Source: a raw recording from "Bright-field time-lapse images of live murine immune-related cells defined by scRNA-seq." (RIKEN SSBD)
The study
The depositors filmed single live mouse cells, isolated them with an automated cell picker and used single-cell RNA sequencing to give each cell its type. One set covers three cell lines (T cell, leukemia, hematopoietic progenitor); the other covers primary CD4+ T, CD8+ T and B cells from blood.

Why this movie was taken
It is one of many recordings in a collection pairing label-free movies with sequencing-defined cell types, and was not chosen for any event. The cell was assigned to the leukemia line; the three lines appear to have been imaged as a mixture (inferred from the file name). No treatment, stimulus or control is recorded; medium, temperature and substrate are unknown. Greyscale bright field, one focal plane, Nikon Ti2-E, 20x objective. There is no reporter: brightness is optical contrast and depends on focus. 30 frames, 1 min apart, 0 to 29 min. The field is a 32 x 32 µm crop, enlarged 4x (0.08 µm per pixel as shown; original sampling 0.32 µm), with fixed contrast and no frames dropped or averaged. The crop appears re-centred on the cell in each frame (inferred), so travel across the dish cannot be read.

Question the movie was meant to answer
No specific question is stated for this movie; what do the cell's outline, surface and internal texture look like, and do they change over 29 min?

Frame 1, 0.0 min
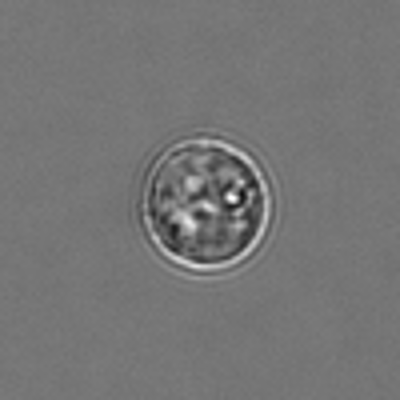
This is a single living mouse leukemia cell, identified as such by its later transcriptome. Cells of this kind usually grow in suspension, where a contractile actin–myosin cortex under the plasma membrane holds them round against internal pressure. In leukemic blasts generally, a large nucleus fills much of the volume, leaving a thin cytoplasm for mitochondria, lysosomes, vesicles and lipid droplets. Local weakening of the cortex can produce blebs, and polarised actin growth can produce protrusions, so the outline reports cortical state while moving internal texture reports organelle traffic. With no stimulus recorded, the movie probes unprompted behaviour over half an hour.

At the start the cell is nearly circular and about 10 µm across, with no bleb, uropod or lamellipod, which fits even cortical tension and little or no adhesion or polarity. Its continuous edge and structured interior suggest an intact membrane, though one frame cannot prove viability. One highly refractile granule lies a little less than halfway from the cell's centre to its edge, probably a lipid droplet or dense vesicle. In a cell with a large nucleus that could put it beside, above or below the nucleus. The rest is coarse mottling from overlapping organelles and perhaps chromatin; I cannot trace a nuclear envelope, so an interphase nucleus and early mitotic rounding both remain possible. Contrast depends on focus, so only persistent or moving structures will be informative.

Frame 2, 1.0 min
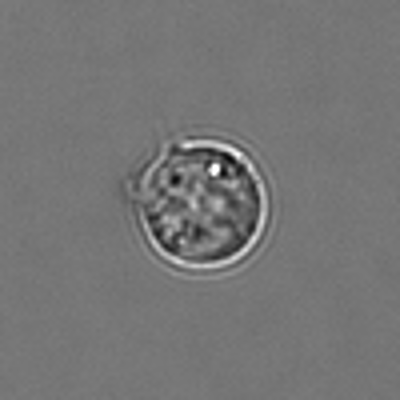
The cell has lost its even roundness on one side, which suggests its cortex is now locally remodelled. Two short projections, each about 1–2 µm including their faint tips, stand roughly 5 µm apart, and the edge between them is flatter and fainter. The rest of the outline stays smooth and the diameter is about the same, so this is a local change rather than general swelling or collapse. The pointed tips favour actin-driven microspikes or a small ruffle cut by the focal plane over a rounded, pressure-driven bleb, but one frame cannot settle that.

The refractile granule, if it is the same one, has moved about 2.5 µm: some 55° around the cell's centre and nearly 1 µm outward. The coarse mottling has also rearranged and does not follow a 55° turn, so a simple in-plane rotation is excluded. The cell may have rolled about another axis, as a weakly attached cell can, with organelle movement and focus contributing. Rolling could also have brought existing projections into view, so their formation within this minute is not certain.

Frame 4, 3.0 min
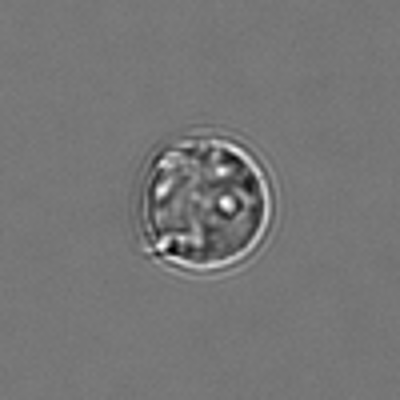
The cell surface is turning over within a minute or two, and mostly on one side. The two projections are largely gone by 2 min, leaving a nearly round outline. By 3 min a short tip stands about 4–5 µm along the edge from the nearer of the two, continuous with a strongly refractile band running about 3 µm inward. This looks like a membrane fold or ruffle seen partly from above. Rapid actin assembly and disassembly would suit that speed, and no rounded bleb is visible.

The opposite edge stays smooth and the diameter stays near 10 µm, so the cell has probably acquired an active side without shrinking or spreading. Unrestricted rolling is less likely, though partial rotation could still carry folds in and out of view. The earlier reading of the mottling as organelles was too narrow, since some of it may be surface folds. A bright spot with a dark rim, about 1 µm wide, now lies inside the outline. It could be a vesicle, a droplet or the original granule at another depth.

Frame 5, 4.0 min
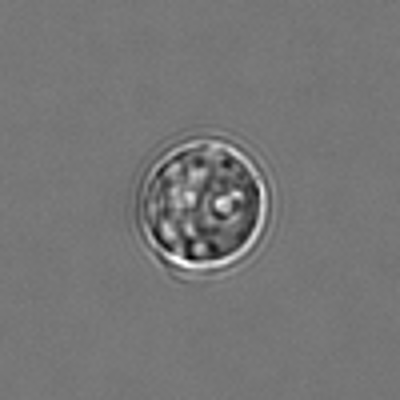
The active side has smoothed out again, so the cell has returned to a nearly circular outline at about the same 10 µm diameter. The tip and the refractile band behind it are gone within one minute. The cell has probably dismantled the actin supporting the fold and drawn the membrane back under cortical tension, though a fold lying out of focus could also vanish. A faint bulge in the outer fringe near the tip's former position may be a remnant.

The bright, dark-rimmed spot stays at almost the same place, shifting only a few tenths of a micrometre. If it is the same body, it argues against a large roll carrying the fold away, and favours local surface remodelling. A smaller bright spot now lies about 1.3 µm from it, perhaps a second vesicle or droplet that moved into focus; budding cannot be claimed. Elsewhere, micrometre-sized spots replace the earlier streaks on the formerly ruffled side, so those streaks may have been mostly surface folds.

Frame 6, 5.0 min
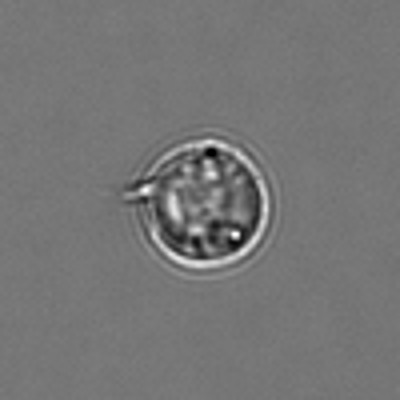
The cell now carries a slender process about 2 µm long, with a fainter continuation perhaps 1–1.5 µm beyond it. It is under 1 µm wide and brightest at its base, so it looks more like an actin-bundled protrusion or narrow fold than a rounded bleb. If it grew within this minute, its bright part needed at least about 0.03 µm/s, within the 0.01–0.06 µm/s measured for filopodia carrying different tip myosins in COS7 cells (PMC10801316). It could also be a membrane tether drawn out at a sticking point as the cell drifted, or a process that rotated into focus.

It emerges roughly 7 µm around the edge from the faint bulge, which is gone, so it is not simply regrowth of the earlier tip. The main body stays round at about 10 µm, so cortical tension still dominates.

Inside, a compact bright spot lies about 2.8 µm from the former dark-rimmed body, and almost all the mottling has changed. The stable spot weakened the case for rolling up to 4 min, but rolling is again plausible here.

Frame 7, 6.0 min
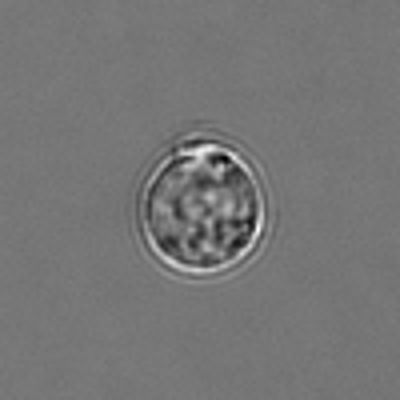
The cell has lost its slender process from view and now carries a low fold lying almost flat against its edge. The fold is about 3 µm long, and its free end sits roughly 4 µm around the rim from where the process stood. The cell may have retracted the process and raised a new ruffle, or the same structure may have folded down and been carried sideways by cortical flow or a partial roll. A broad, flattened shape suits an actin-supported membrane ruffle better than a tether under tension, but says little about the earlier process if this is a different structure.

The compact bright body has faded, and the mottling has changed again. A dark spot near the fold may be the one seen there before, displaced by only about 1 µm; if so, simple in-plane rotation is too small to explain the fold's position. Tilting or a focus change remains possible. The rest of the outline stays smooth and near 10 µm, so remodelling is still local.

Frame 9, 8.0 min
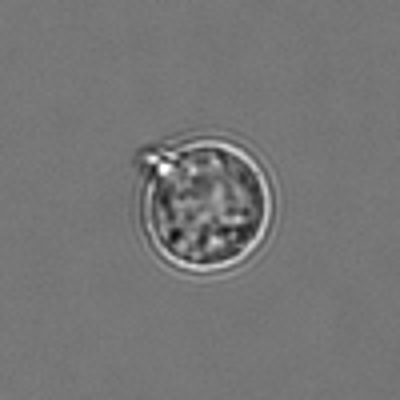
The cell has flattened its fold and then put out a new projection, so its surface keeps cycling without settling into a stable front. At 7 min the fold is gone and the outline is nearly round, only fainter on one flank. By 8 min that flank carries a knobby process reaching about 1.7 µm beyond the rim, roughly 2 µm around the edge from the earlier fold's free end. Two refractile bodies straddle its base; they may be dense vesicles or a crumpled ruffle focusing light.

At 7 min a ring about 1.5–2 µm wide lay just inside the former fold. It could be a ruffle closing into a cup, as in macropinocytosis in other cells, or a projection seen end-on. The ring is not recognisable at 8 min, so uptake is unproven. As the fold was lost, the internal mottling partly kept its pattern without turning, so local flattening fits better than a large roll. By 8 min the pattern matches less well, and a lasting protrusion tilted into view remains possible for the new knob. The rest of the cortex stays smooth, and the body stays near 10 µm.

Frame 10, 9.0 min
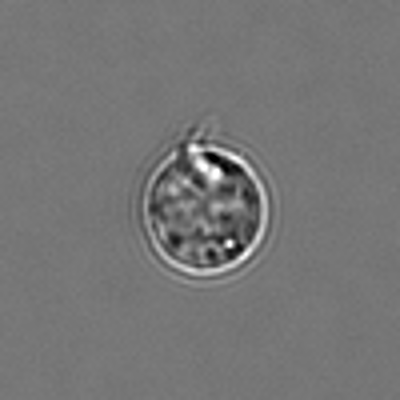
The cell has moved its active site, or opened a new one, about 3 µm around the edge, and now carries a large fold there. The knobby process is gone from its old position, where the rim is smooth again. At the new site a refractile band runs about 3 µm inward with a dark crescent beside it, and a faint, thin process reaches roughly 2 µm outward. The rim is interrupted for about 1 µm beside the band, probably where the fold crosses the edge out of focus; with the body still round and near 10 µm, rupture is unlikely. The arrangement resembles the tip and band at 3 min, so this may be a recurrent actin-supported ruffle.

The dark spot on the far side of the cell shifted by only about 0.5 µm. If it is the same spot, a rigid in-plane turn cannot explain the shift, leaving lateral cortical flow, new assembly or tilting. A compact bright granule has sharpened opposite the fold, perhaps a droplet or vesicle entering focus.

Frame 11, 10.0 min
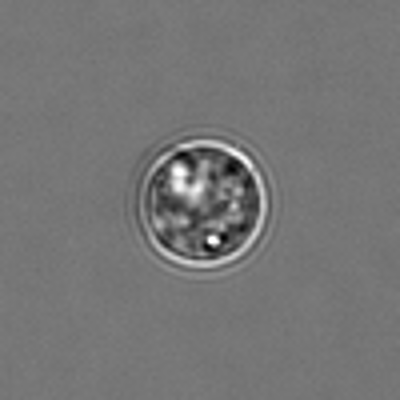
The cell has closed its outline again, and the large fold has either collapsed or swung over the body. The outer process is gone, the interrupted stretch of rim is now continuous, and the diameter remains about 10 µm, which further weakens rupture as an explanation for that gap.

The refractile band is replaced by a softer, V-shaped group of bright patches about 1.5–3.5 µm inside the edge. If these are the same membrane, the fold has moved over the upper or lower surface and is seen face-on. Otherwise it was dismantled, and the patches are new folds or organelles coming into focus.

The compact granule, if it is the same one, has brightened and moved about 1 µm. It and the patches shifted toward the same flank, whereas in-plane rotation would carry them in opposite directions. A partial roll, or tilt, fits this better, so one lasting fold turning in and out of profile now deserves as much weight as repeated actin assembly. Independent organelle transport could also explain the granule.

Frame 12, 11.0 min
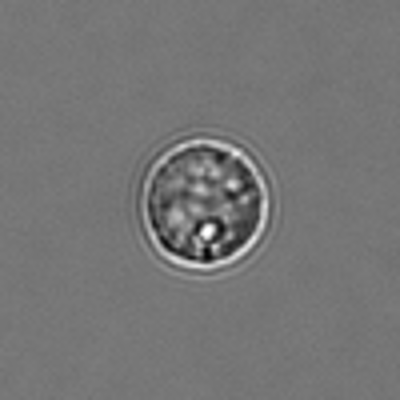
The cell is in one of its quiet phases. It has no projection beyond the rim, the outline is continuous, and the diameter stays near 10 µm, so cortical tension still holds it round. The V-shaped patches have gone, leaving weak mottling, and no fold has reappeared in profile. If they were membrane folded over the body, the fold has either been dismantled or turned out of focus, and the frames cannot separate these.

The compact granule is probably the same body. It has moved about 0.9 µm inward and gained a broader dark surround, which suggests a change in depth as well as position. Simple in-plane rotation would keep it at the same distance from the centre, so a tilt or independent transport fits better. Its persistence as a bright, compact body favours a droplet or dense vesicle over a passing surface fold. A dark spot flanked by two bright ones now lies between it and the rim, perhaps neighbouring vesicles or a small fold; a connection to the granule is not established.

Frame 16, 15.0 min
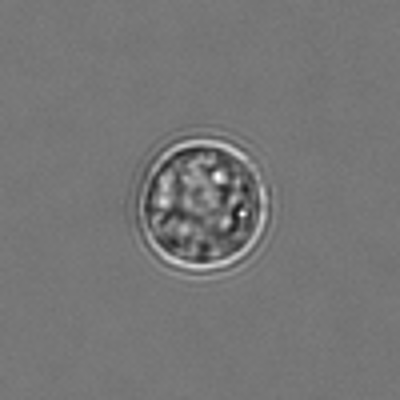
The cell raises and then loses a large fold, and turning of the whole cell explains only part of this. The compact granule, if it is the same one, shifts about 50° around the cell's centre by 12 min, then some 27° back by 13 min. Over that second step a refractile knob on the rim moves only about 10° in the same sense. A small in-plane turn may contribute, but there is no steady rotation.

By 14 min the active rim site lies some 30° further round and has become a ragged fold reaching about 2 µm outward, with the rim broken beside it and a thin spike 5 µm away. The internal mottling keeps its pattern and turns by only about 5°, so the fold was not carried there by the cell turning; new actin assembly or sideways flow of the cortex fits better. By 15 min both are gone, leaving a continuous outline still near 10 µm across. Two compact bright bodies shifted only 0.5–0.7 µm, so, if they are the same bodies, actin disassembly and membrane retraction fit better than a large roll. The granule is no longer identifiable after 13 min, perhaps because it left focus.

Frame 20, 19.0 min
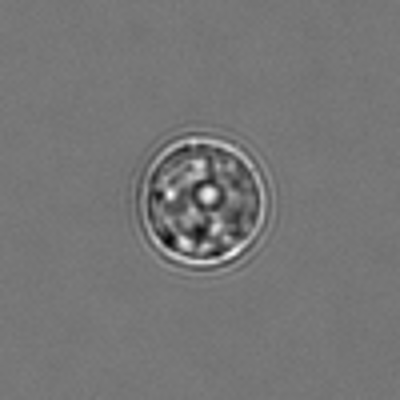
The cell still raises surface folds, and it seems to tumble through only part of this interval. At 16 min a faint veil reaches about 2–3 µm beyond an intact rim, probably a thin ruffle mostly out of focus. The internal mottling kept its pattern from 15 min with a turn of about 6°, so a large roll did not bring the veil into view; it was probably raised locally or shifted in depth. At 17 min a refractile fold lies flat on the rim, roughly 4 µm further around; by 18 min the outline is smooth again, with only slight rim brightening at 19 min. The veil shows that a protrusion can lie almost wholly outside the focal plane, so retraction at 15 min is not certain.

Between 16 and 18 min the bright bodies and mottling are reshuffled, which fits rolling or internal rearrangement. From 18 to 19 min the mottling partly holds again. The dark-rimmed body near the cell's centre at 19 min, with a bright core about 1 µm across, lies within about 0.5 µm of a blurred bright patch at 18 min. It may have come into focus there rather than travelled. It is probably a vesicle or droplet; macropinosome identity is unproven. The diameter holds near 10 µm, so there is no sign of swelling or shrinkage.

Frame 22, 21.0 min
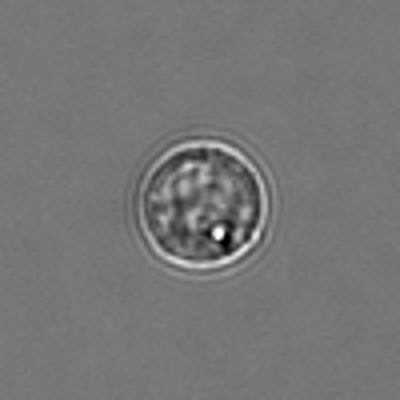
The cell has entered a quiet surface phase, but its interior is still being reshuffled, which fits a smooth, round cell tumbling rather than its rim remodelling. No process projects at 20 or 21 min and the outline stays continuous; a short bright thickening on the rim at 21 min could be a low fold. The body measures only about 0.2 µm wider than at 19 min, too little to call swelling, since earlier minutes vary as much and the rim is also slightly broader, as a focus change would make it.

The central dark-rimmed body is gone by 20 min, when a compact granule lies just inside the rim. At 21 min a similar granule sits about 5.5 µm away, on the opposite side of the centre. Motor-driven transport can cover that in a minute, but the surrounding mottling changed too, so a roll is likelier, or these are two granules. If all three are one droplet, its apparent core changed from about 1 µm to 0.6 and then 0.8 µm, probably with depth, so that size should not be used to identify a vesicle.

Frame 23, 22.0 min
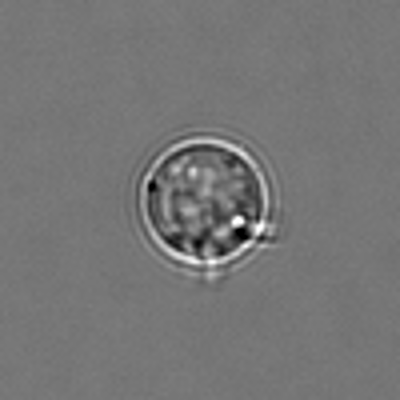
The cell has left its quiet phase and now carries two projections, each about 1–1.5 µm beyond the rim and roughly 5 µm apart along it. The larger one, a knob with a ragged outer edge, stands within about 0.3 µm of the rim thickening at 21 min, which was therefore probably a low fold that has since risen by actin assembly or tilted into profile. The second stands where the rim was smooth.

Paired projections about this far apart also appeared at 1 and 14 min. In macrophages, two filamentous extensions can hold up a single ruffle between them (PMC11507850), so a pair may be one structure. That recurrence favours a lasting pair turning in and out of view, though a cortex that repeatedly raises folds could produce similar spacing by chance.

The compact granule, if it is the same one, shifted about 1.5 µm, some 30° around the centre and slightly outward, while the neighbouring rim site barely moved. Simple in-plane rotation cannot explain both; tilt or independent organelle transport could. The body remains round at about 10 µm, so the cortex still contains this activity locally.

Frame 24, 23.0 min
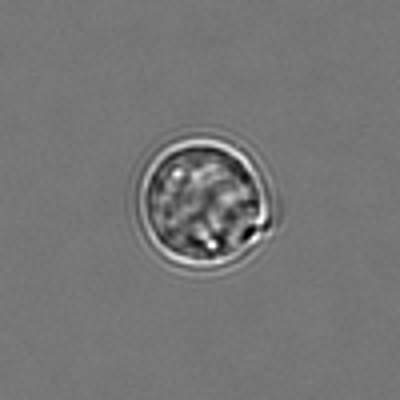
The cell has reduced its activity to one site, where the rim now looks creased rather than drawn out. The larger knob has shortened to a lip less than about 1 µm long, within about 0.3 µm of its former place, with a dark slit interrupting the edge. The neighbouring flank has straightened towards it. This probably is a fold collapsing against the cortex and overlapping the rim; with the body still round and near 10 µm, rupture is unlikely.

The second projection has gone. A compact bright body now lies about 1.5 µm inside its former base, which could be that process tilted over the body. It could also be the earlier granule, but that requires a 2.8 µm move, nearly 50° around the centre, while the knob site and the dark patch at its base barely shifted. In-plane rotation is excluded; tilt or independent transport remains possible. Separate loss of one projection weakens the lasting-pair idea without disproving it.

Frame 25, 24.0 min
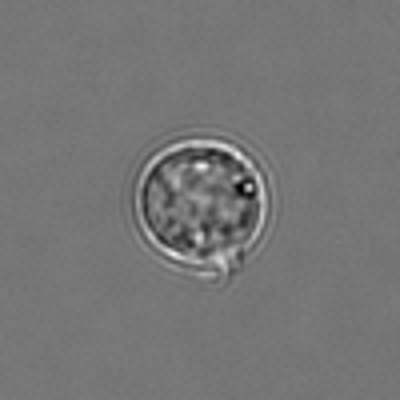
The cell has kept one active site, but it now lies about 3–4 µm further around the edge, and part of that shift may be the cell turning. The creased rim has become smooth and convex where the lip was, and the new site carries a pale, hooked process reaching about 1–1.5 µm outward, with the rim blurred and broken at its base. A bright internal body on the far side appears displaced in the same direction by about 40°, as a near in-plane turn would produce. The rest of the mottling follows such a turn only weakly, so new assembly at a second site is about as likely. The fold also changed shape, so it was probably remodelled or tilted in either case.

A sharp granule with a dark surround now sits just inside another part of the rim. Being the compact body of 23 min would require about 5.4 µm of travel against that turn, so a different granule entering focus is likelier. A short bright streak outside the rim may be the edge of a thin ruffle, or a distorted optical fringe. The body stays round at about 10 µm, with no sign of rupture or general cortical failure.

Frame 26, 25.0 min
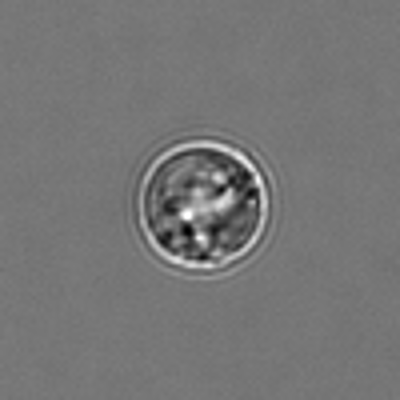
The cell has withdrawn or flattened the hooked process almost where it stood, leaving a continuous outline still near 10 µm across. A small step in the rim lies within about 0.5 µm of the process's former base, and a bright internal body beside it has hardly moved. If that step is a remnant, local retraction, probably by actin disassembly under cortical tension, fits better than a large in-plane turn. The healed gap at its base again argues against rupture.

The interior nevertheless has stronger contrast, with a curved bright band about 4 µm long across its middle, ending in a compact bright spot. It may be a ruffle on the upper or lower surface seen face-on, or organelles entering focus. It lies over 4 µm from the step, too far for the short visible process simply to have folded there. The sharp granule is lost or reduced to a faint spot about 1.2 µm along the rim, so a partial tilt or change in depth probably also contributes.

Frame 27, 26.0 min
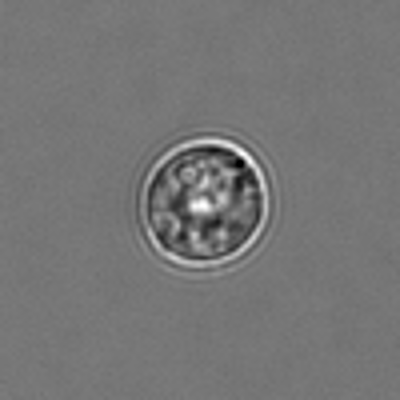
The cell has settled into another quiet surface phase: the small step in the rim is gone, and the outline is smooth, continuous and still about 10 µm across. The last trace of the hooked process has probably been drawn flat by cortical tension, although a tilt could also have taken it out of profile.

Inside, the curved band has broken up. A two-lobed bright patch, nearly 2 µm wide, now lies near the cell's centre, about 1.3 µm from the band's former end spot. If they are the same body, it moved inward, which simple in-plane rotation cannot produce; tilt, organelle transport or two vesicles overlapping would fit. The band's loss within a minute suits a passing surface fold or a focus change better than a stable organelle.

A ring just over 1 µm wide and a curved arc near the edge have also come into view. They could be vesicles or small folds seen face-on, and one frame gives no evidence of uptake.

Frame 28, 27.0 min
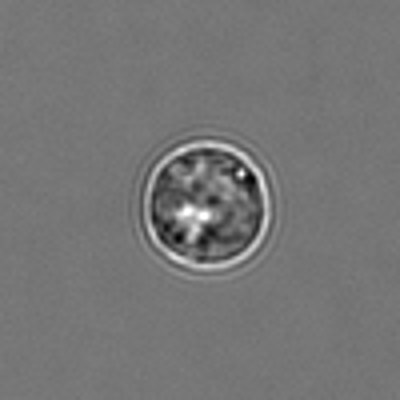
The cell remains in its quiet surface phase, with a smooth, closed outline still near 10 µm across, so cortical tension continues to hold it round while its contents shift.

The two-lobed patch now reads as two bright bodies about 1.3 µm apart, up from roughly 0.8 µm. This supports the overlapping-vesicle reading, although the two could also be peaks of one surface fold, and one body dividing is not shown. The pair lies about 0.7 µm further from the cell's centre, with a bright limb beside it, a change that simple in-plane rotation cannot produce. A small tilt or organelle transport would fit.

A sharp granule has appeared about 1 µm inside the rim, some 0.7 µm from a black spot seen there a minute ago. The two may be one droplet or dense vesicle, since refractile bodies can reverse contrast with focus, so its appearance need not mean arrival. The curved arc is gone and the ring is at best a blurred curl, so neither gives evidence of uptake.

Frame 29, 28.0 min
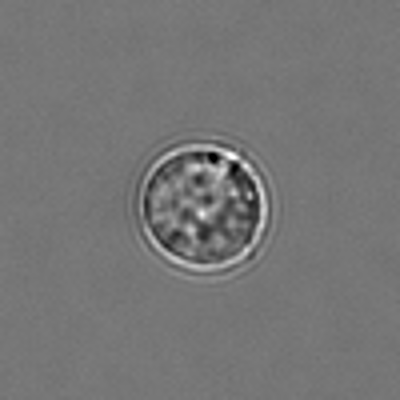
The cell has ended its quiet phase and is disturbing its rim at one site, probably raising a low fold. The edge brightens and buckles slightly over about 2 µm, with two black spots just inside it about 1.9 µm apart and a pale limb between them; nothing yet projects clearly beyond the rim. A fainter nick lies roughly a quarter-turn or more around the edge, and the body stays round near 10 µm.

Unlike in many earlier minutes, several dark spots and one of the paired bright bodies near the cell's centre stay within about 0.6 µm of their former places. If they are the same structures, a large roll is unlikely, and local actin-driven remodelling better explains the new rim site, though a small tilt could still contribute.

The other bright body has faded from view, which favours two separate structures over one body. The sharp peripheral granule is also missing from its place; a smaller spot 1.8 µm away might be it, but the match is insecure.

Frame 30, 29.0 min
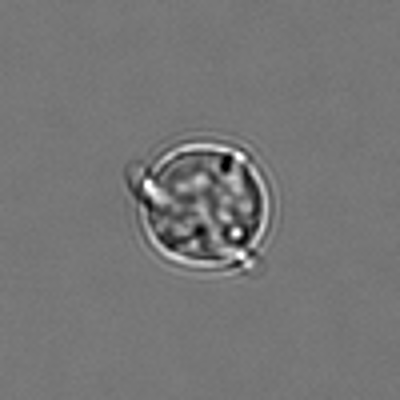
The cell ends the movie with three active surface sites spread around its edge, so the activity is not confined to one side, as I suggested at 3 min. The faint nick has become a crossed, refractile process projecting about 1 µm. On the far side, where the rim was smooth, a bright band runs about 2 µm inward and a thin veil reaches roughly 1.5 µm outward, much like the earlier ruffles. The low fold is now a compact bright spot on the rim.

Both older rim sites and a deep dark spot shifted in the same direction, by roughly 7–20°, which fits a small in-plane turn. That cannot have carried the far-side fold into place. The rest of the mottling follows this turn only weakly and is otherwise rearranged, so local actin assembly and a tilt about another axis remain about equally likely. The sharp, dark-ringed granule is probably a droplet or vesicle entering focus. With the body still round near 10 µm, the cortex appears to contain repeated folding without forming a stable front.

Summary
This leukemia cell keeps a round body while repeatedly folding its surface. In suspension cells generally, a contractile actin–myosin cortex holds the body round against internal pressure, and local actin assembly raises ruffles and thin processes. Here the body stayed between about 9.6 and 9.9 µm across. Folds or projections appeared at 1 and 3 min, then a slender process at 5 min and a flattened fold at 6 min. More followed at 8–9, 12–14, 16–17, 22–24 and 28–29 min, with smooth phases between, notably at 4, 11, 15, 18, 20 and 26–27 min. Most forms lasted only a minute or two, and no stable front, spreading or division was seen.

The interior was also reshuffled in many minutes, probably by tumbling, organelle transport and depth changes together. Tumbling can carry a lasting fold in and out of profile, so not every appearance is new assembly. Local change is best supported at 4, 14, 16 and 25 min, and less firmly at 7 min. At those times folds came or went while the internal mottling kept its pattern and turned by about 6° or less. At 29 min the interior did not hold in this way.

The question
The movie answers this partly. The outline is a nearly circular, continuous edge (0, 15 min), interrupted locally by folds, thin veils and short processes (6, 24, 29 min). It changes from minute to minute, but overall size does not measurably change. Rim gaps at 9, 14 and 24 min closed by the next frame without swelling or collapse, so they were probably folds crossing the edge out of focus.

The interior is coarse mottling with refractile granules. Its pattern is partly kept over some single minutes and largely lost over several. Its identity is not answered: no nuclear envelope could be traced, granules could not be followed securely, and one focal plane cannot fully separate rotation, transport and remodelling. Two other leukemia cells in the collection are also round and raise brief folds, while a third is elongated with a trailing tip. A round outline therefore does not define this line, and these few cells cannot show what distinguishes it from the others.

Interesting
1. The cell folds its surface intermittently without a recorded stimulus, and by 29 min at widely separated sites. This could mean an excitable actin cortex without stable polarity. I am confident that the folds recur, and moderately confident that several are newly built or withdrawn in place. Another round leukemia cell in the collection raises and loses folds while its internal landmarks stay put for minutes, so such cycling does not require tumbling. Fast volumetric imaging of F-actin and membrane, with and without an Arp2/3 inhibitor, would test it.

2. A single internal body and a rim site sometimes shift in the same sense (12–13, 23–24 min), but the rest of the interior follows only weakly. At 13–14 min a rim site moved some 30° while the interior turned about 5°. The surface may therefore slide or reassemble independently of the contents, with some passive tumbling at other times. I have low confidence in any particular turn. A labelled nucleus plus surface-bound beads would measure rotation, and blocking actin would test the drive.

3. Compact refractile granules recur (0, 9–13, 15, 20–24, 29 min), and a ring lay beneath a former fold at 7 min. The granules could be lipid droplets or dense vesicles; the ring could be a macropinocytic cup, with low confidence. A neutral-lipid dye and fluorescent dextran uptake would distinguish these.

